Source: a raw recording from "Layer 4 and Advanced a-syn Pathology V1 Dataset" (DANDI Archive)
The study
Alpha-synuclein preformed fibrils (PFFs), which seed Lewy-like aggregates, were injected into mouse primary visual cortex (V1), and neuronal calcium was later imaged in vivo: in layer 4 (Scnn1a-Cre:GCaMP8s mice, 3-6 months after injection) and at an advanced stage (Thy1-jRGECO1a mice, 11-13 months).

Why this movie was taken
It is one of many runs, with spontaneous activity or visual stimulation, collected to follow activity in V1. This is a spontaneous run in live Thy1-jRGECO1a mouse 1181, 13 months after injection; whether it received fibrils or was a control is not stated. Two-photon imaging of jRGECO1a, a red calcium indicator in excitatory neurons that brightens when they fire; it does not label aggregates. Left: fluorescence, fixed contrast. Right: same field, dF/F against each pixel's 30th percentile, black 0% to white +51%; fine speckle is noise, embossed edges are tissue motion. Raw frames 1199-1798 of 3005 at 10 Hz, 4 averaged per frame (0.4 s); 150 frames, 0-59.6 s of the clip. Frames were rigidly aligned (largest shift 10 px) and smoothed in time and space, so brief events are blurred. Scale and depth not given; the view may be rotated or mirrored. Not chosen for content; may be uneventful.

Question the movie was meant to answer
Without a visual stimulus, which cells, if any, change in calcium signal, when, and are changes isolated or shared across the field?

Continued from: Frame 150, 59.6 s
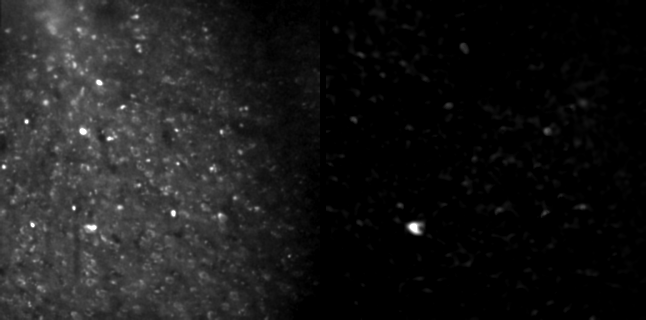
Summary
V1's excitatory neurons fire on internal drive when no stimulus is given. Spikes admit calcium, jRGECO1a brightens, and pumps then clear the calcium. For the first 8 s no cell clearly fired. One neuron then lit between 14.4 and 16 s, just after a shared rise, reaching about three times its quiet fluorescence. It declined slowly but never returned to rest: about 60% of the rise remained at 32 s, over half at 39-54 s, and a third at the end. A dip at 36-38 s coincided with strong tissue blur. A second neuron was high at 44.8 s, low at 47.2 s, high at 48.4 s and low by 50.8 s, then held a plateau from 52.0 s to the end. Such long elevations suggest repeated firing, or slow clearance in the first cell.

Ten diffuse rises (about 9, 10, 12, 14, 19, 27, 33, 36, 40 and 56 s) were each strongest at one margin and corner. Several may have lasted no more than about 0.4 s before smoothing. Neuropil calcium probably explains most of them, with some tissue movement mixed in.

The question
The movie answers this partly. Isolated changes are clear: the first neuron is absent at 0.0 s, intense at 18.8 s and still raised at 33.2 and 40.8 s. The second is strong at 59.6 s. Both also brighten in raw fluorescence, no neighbour matches them, and their schedules differ. No other soma convincingly fired, although smoothing and motion could hide brief or weak events.

Shared changes also occur. The diffuse signal at 18.8 and 33.2 s spans much of the field and is gone at 40.8 s. Steady bodies look dark then because the added light is small against their high baseline; they mostly keep their sharpness. The strongest blur, at 37-38 s, brings no rise. Neuropil is therefore the likelier source, but without a calcium-insensitive reference the movie cannot exclude a small focus shift or stray light, nor link any change to alpha-synuclein.

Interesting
1. Two neurons stayed raised, for about 45 s and more than 7 s, amid quiet neighbours. This could mean hyperexcitability, sustained firing or, in the first cell, impaired calcium handling. In another cortex, fibril-seeded mice showed raised spontaneous activity and synchrony [PMC8643497], but this mouse's treatment is unstated. I am confident of the elevations, not of the cause. Targeted electrophysiology during imaging would separate spiking from clearance, and comparing PFF with control mice would test a pathology link.

2. The diffuse rises recur with nearly the same spatial pattern, several about 1-2 s apart early on and then more sparsely. They also end without a tail, which fits a half-decay of 110-180 ms in Thy1-jRGECO1a lines [PMC6181368]. Arousal or rhythmic input may recruit the same neuropil. Running and pupil recordings, with a calcium-insensitive reference fluorophore or fast multiplane imaging, would test this against an axial artefact.

3. Several compact bodies stay very bright without transients, one beside the second neuron. They could be lysosomal indicator, which does accumulate in these lines [PMC6181368], lipofuscin or chronically calcium-loaded cells. Their steadiness is fairly certain, their identity unknown. Spectral imaging, then post-mortem LAMP1 and phospho-synuclein staining of the same cells, would distinguish these.

